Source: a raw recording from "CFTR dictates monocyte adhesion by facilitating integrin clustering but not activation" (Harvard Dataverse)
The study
The authors ask whether and how the chloride channel CFTR affects monocyte adhesion and the integrins involved. The collection films monocytes in a flow chamber on three days, with or without the chemokine CCL2 and with 0, 10 or 50 uM CFTR inhibitor. 'Rolling' files are mostly 60 s long and 'Adherence' files mostly 3 s; these are assay names, not descriptions of each cell.

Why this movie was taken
It is one field of the condition without inhibitor and without CCL2 (the latter inferred from the folder label). Cell source is not recorded for this assay; other folders use human blood monocytes. The paper describes a coating of P-selectin and ICAM-1. Greyscale is transmitted light with DIC-like relief; nothing is fluorescently labelled, so integrins cannot be seen. Flow runs right to left (inferred); the dark band at the top appears to be the channel wall. There are 22 raw frames, 0.1 s apart (inferred), 0 to 2.1 s, about 0.97 um per pixel (inferred), without registration. Shear stress and time since flow began are unknown, and cell density varies between fields.

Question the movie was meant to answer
How do monocytes in this field behave under flow over about 2 s, and which, if any, change position?

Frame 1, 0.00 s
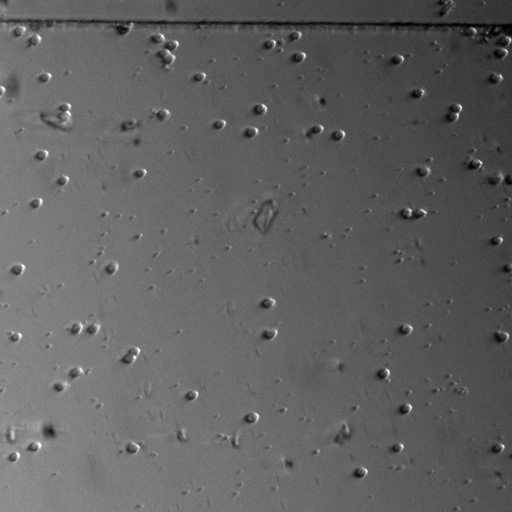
Monocytes here lie on a surface reported to carry P-selectin and ICAM-1, which stand in for inflamed vessel wall. In work on leukocytes generally, PSGL-1 on the microvilli forms fast, short-lived bonds with P-selectin, so a cell pushed by flow tethers and rolls as bonds break at its rear and form at its front. Firm arrest needs integrins, mainly LFA-1 and Mac-1 on ICAM-1, to shift to a high-affinity, clustered state. Chemokines such as CCL2, acting through CCR2, can drive that shift within seconds. This field has neither CCL2 nor CFTR inhibitor, so it probes baseline adhesion, against which any role for CFTR would be judged.

Several dozen cells already sit at the surface, in similar focus, mostly singly with a few touching pairs and small groups. They are compact and rounded, with no broad lamellipodia, so they have not visibly spread. That fits selectin tethering, recent integrin arrest or simple settling, and one frame cannot separate these. The much smaller bodies among them are probably platelets or cell debris. Only displacement along the flow over the next 2 s can show which cells are held, and even a stationary cell will not reveal which receptor holds it.

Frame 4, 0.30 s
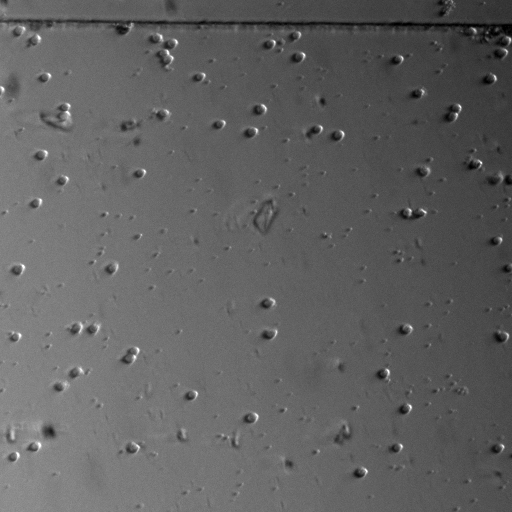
One monocyte on the upstream side, near the channel wall, is slipping along the surface in an uneven step. It moves downstream by a little under half its diameter, most of that in the first 0.1 s, then slows almost to a halt. That burst and slowing fit a few adhesive bonds giving way and others catching or taking up load, as described for selectin rolling on P-selectin. A brief surface slip against drag, without specific bonds, could look similar, and the cell may not stay held.

The small cluster by the wall creeps the same way by only a small fraction of a cell diameter, and the stacked pair downstream of the jumping cell barely shifts. Fixed debris keeps its place, so this is not stage drift. Most other monocytes hold position or shift no more than slightly. Their attachments therefore resist flow on this time scale even without added CCL2, though 0.3 s cannot separate integrin arrest from a pause between selectin steps.

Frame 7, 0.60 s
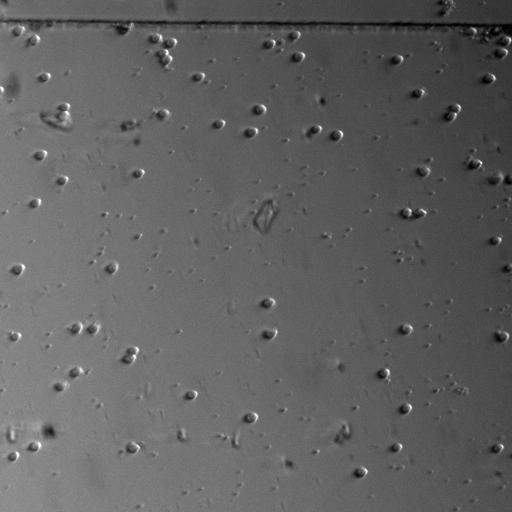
The population is adhering in two ways: a subset of monocytes creeps slowly downstream while close neighbours hold. The creep is not newly started, since the same cells were already edging downstream in the first 0.3 s at a similar pace. Single cells scattered across the field, together with the upper cell of one touching pair, shift by about 0.5 to 1.4 µm in 0.3 s, or roughly 2 to 5 µm per second, while the small surface-bound bodies beside them stay put. The monocyte that jumped earlier also only creeps now, by a little over 1 µm, so its burst has not resumed.

Such slow travel, far below the earlier jump, fits rolling in which several P-selectin–PSGL-1 bonds share the load and break a few at a time. Slight stretching of tethers or tilting of a held cell under drag could give the same small shift, and rotation cannot be seen. Other monocytes, including many in the lower half, show no measurable movement, probably because they have more bonds or some integrin engagement. No cell visibly detaches or spreads.

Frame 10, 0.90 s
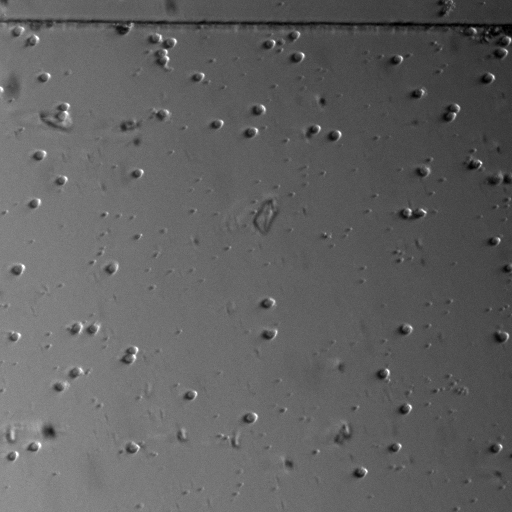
Creeping continues, but at uneven speeds, as expected if each monocyte's load rests on its own small, changing set of bonds. Two single cells in the upper half now lead the isolated cells, each moving about 1.7 µm downstream in 0.3 s (5–6 µm/s). One keeps advancing in small increments rather than a single jump, which favours slow rolling over a sudden slip. The other had barely crept before and picks up speed abruptly. A close neighbour and several lower-half cells show no measurable shift, so local flow alone does not readily explain the difference. Probably they have more P-selectin bonds or some integrin engagement.

In the small group by the wall, the lowest monocyte moves faster still, about 3 µm, with half of that in 0.1 s, while the one touching it shifts about 1 µm, so it swings beneath its neighbour. Its neighbour is better anchored, and contact or cell–cell adhesion may guide that swing. The monocyte that jumped earlier still only creeps, at under 1 µm over this interval. No cell visibly detaches or spreads.

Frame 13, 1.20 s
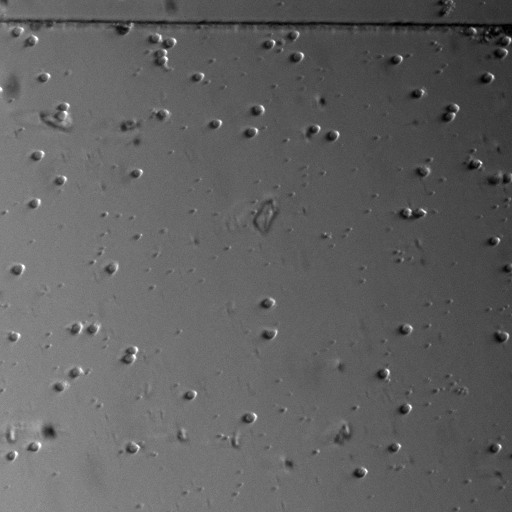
Slow rolling persists without a switch to firm arrest. The two leading single monocytes in the upper half each travel about another 1.6–2 µm downstream, and a third single cell farther downstream now matches them. The more upstream leader advances in small, similar increments, so it is probably held continuously by a few P-selectin–PSGL-1 bonds that turn over at similar rates, rather than by bonds failing all at once. Repeated travel in one direction also makes tether stretch or tilting a less likely full explanation.

The stacked pair on the upstream side creeps a little under 1 µm with both cells moving together, so the two may share their load through cell–cell contact. In the wall group the lowest cell still gains slightly on its neighbour, about 1.2 against 0.5 µm, so its swing is slowing rather than finished.

Elsewhere, some cells creep 0.5–1 µm, while the close neighbour of the leaders and many lower-half cells stay put. Those cells are held by stronger attachments, though whether integrins contribute remains unseen. No cell visibly detaches or spreads.

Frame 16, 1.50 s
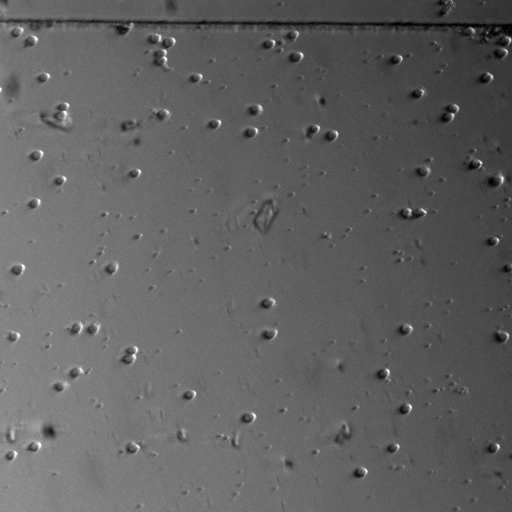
One monocyte at the upstream edge of the upper half, in view there since the start, skips along the surface and is then caught again. It moves downstream by roughly 9 µm, less than a cell diameter, within about 0.2 s, then shifts only about 1 µm by 1.50 s. That fits the loss of its load-bearing bonds, brief travel at or near the surface and rapid retethering, probably through P-selectin–PSGL-1. It blurs on the way and comes to lie over a fixed, out-of-focus body, which makes its exact position uncertain, and 0.1 s of near rest does not show firm arrest.

A cell beside the channel wall on the upstream side, motionless until 1.20 s, starts to give way: it slides about 1.6 µm, faster in each successive frame, as if its bonds are failing in turn.

Slow rolling continues elsewhere. The earlier leaders slow to about 1 µm, while another upper-half single cell moves about 2.4 µm, most of it in the last 0.1 s. Others in both halves creep 1–2 µm, so creep is not confined to the upper half. That faster cell's close neighbour and many lower-half cells do not shift measurably. Baseline attachment here still ranges from slow rolling to holding, with no visible spreading.

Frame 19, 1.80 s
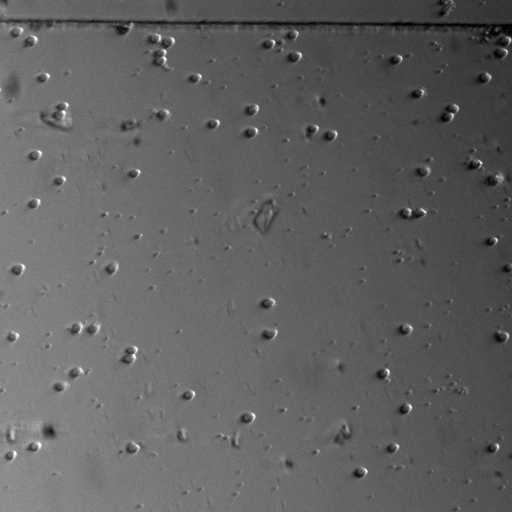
The cell beside the channel wall loses its last hold and is swept away, the first detachment in this movie. It had stayed in place for over a second, slid slightly, and between 1.50 and 1.60 s leaves its spot. It then appears as a motion-blurred streak running downstream along the wall at about 570 µm/s, over a hundred times faster than the typical creep. The contrast shows how much of the flow's pull the adhesive bonds carry in the cells that creep or hold. It also shows that a monocyte still for a second need not be firmly arrested. By 1.80 s it has not been recaptured.

One upper-half roller steps unevenly. It moves about 3 µm, 2 µm of that in the first 0.1 s, completing a burst that began just before 1.50 s, then slows, while its close neighbour stays put. Probably one or two load-bearing P-selectin–PSGL-1 bonds broke and the remaining or new bonds took up the pull. In neutrophils rolling on P-selectin, the break of a single tether gives such a forward microjump (PMC4928115).

The monocyte that skipped at the upstream edge creeps about 4 µm further, which supports recapture into slow rolling rather than firm arrest. Several other single cells creep about 1–2 µm. Many others hold, and none visibly spreads.

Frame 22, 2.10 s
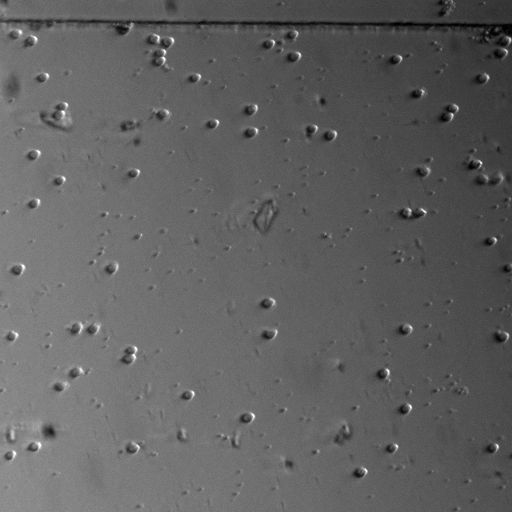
The monocyte at the upstream edge of the upper half slips again, so its earlier recapture was only temporary. It creeps about 2 µm until 2.00 s while overlapping the fixed out-of-focus body, then by 2.10 s lies about 9 µm farther downstream, clear of that body, which looks as it did before the cell arrived. Its few P-selectin–PSGL-1 bonds probably failed together. A passing cell is unlikely, since a freely carried cell crosses several cell diameters in 0.1 s and smears into a streak. No later frame shows whether it is retethered.

The monocyte released beside the channel wall keeps travelling downstream at about 560 µm/s and has covered roughly 300 µm by 2.10 s. It runs past cells adhering by the wall at an almost steady speed, so neither the coating nor those cells visibly catch it.

Elsewhere, cells in both halves creep about 0.5–2 µm, while many others hold and none visibly spreads. Over 2.1 s, baseline adhesion without added CCL2 therefore ranges from stationary attachment through slow rolling to rare skips and a detachment. Whether integrins hold the stationary cells stays unresolved, and CFTR's role needs the inhibitor fields.

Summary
On P-selectin and ICAM-1, selectin bonds are expected to let monocytes roll under flow, while activated integrins stop them. Neither is visible here, so behaviour is read from movement alone.

From 0.00 s, compact, unspread cells already sit on the surface. An upstream cell slips by under half its diameter by 0.30 s, mostly within 0.1 s, then creeps, covering about 13 µm by 2.10 s. About thirty other scattered cells creep downstream throughout, typically at 2 µm/s, with stretches of 5–10 µm/s and brief steps near 20 µm/s. Over the movie most travel about 1.5–9 µm, while neighbours hold. This fits slow rolling on a few turning-over P-selectin–PSGL-1 bonds.

By 1.40 s an upstream-edge cell skips about 9 µm and is caught, creeps, and slips about 9 µm again by 2.10 s. A wall-side cell, motionless until 1.20 s, slides about 1.6 µm by 1.50 s, then detaches and is carried along the wall at about 560 µm/s, still uncaught at 2.10 s. No cell clearly goes from rolling to lasting arrest.

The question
The movie answers this largely for position, not for mechanism. Comparing 0.00 with 2.10 s shows three behaviours: about twenty-five cells hold to within about 0.3 µm, about thirty creep steadily or in steps, and a few slip, skip or leave. Very few cells fall between holding and creeping, so these look like distinct states on this time scale. The creepers include many upper-half singles, fewer lower-half singles, and cells within touching pairs; most lower-half cells hold. Fixed debris excludes stage drift. The first slip is seen at 0.00–0.30 s, the skip at 1.20–1.40 s, the detachment at 1.50–1.60 s with its streak to 2.10 s, and the second slip at 2.00–2.10 s. The skipping cell overlaps an out-of-focus body, so its distances are approximate. Two seconds cannot prove firm arrest, as the wall cell's release after more than a second of stillness shows, and one uninhibited field says nothing about CFTR.

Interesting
1. Touching cells pivot. The lowest cell in the wall group moves about 9 µm against 4 µm for its neighbour and swings beneath it by 2.10 s, and one lower-half cell shifts about 3 µm while its partner holds. Cell–cell adhesion may restrain rollers, or contact may only shelter them from flow. I am confident of the movement, not the cause. Blocking PSGL-1 or L-selectin on the cells could test for adhesion, with pairs compared to singles; because PSGL-1 also binds the coating, surface attachment must be controlled.

2. Several stationary cells look less smoothly round than creepers, though their shape does not visibly change. They could be starting to flatten, be another subset, or sit differently in focus. Confidence is low. Interference reflection imaging with CD14/CD16 labelling would separate these.

3. Bond support can change abruptly: one upper-half cell moves about 2 µm by 1.20 s, then nearly 7 µm more by 2.10 s, over half of that in 0.2 s. Few-bond statistics or patchy ligand could explain this; I am confident of the unevenness, not its cause. Longer, faster tracking over mapped, varied P-selectin densities could distinguish them.

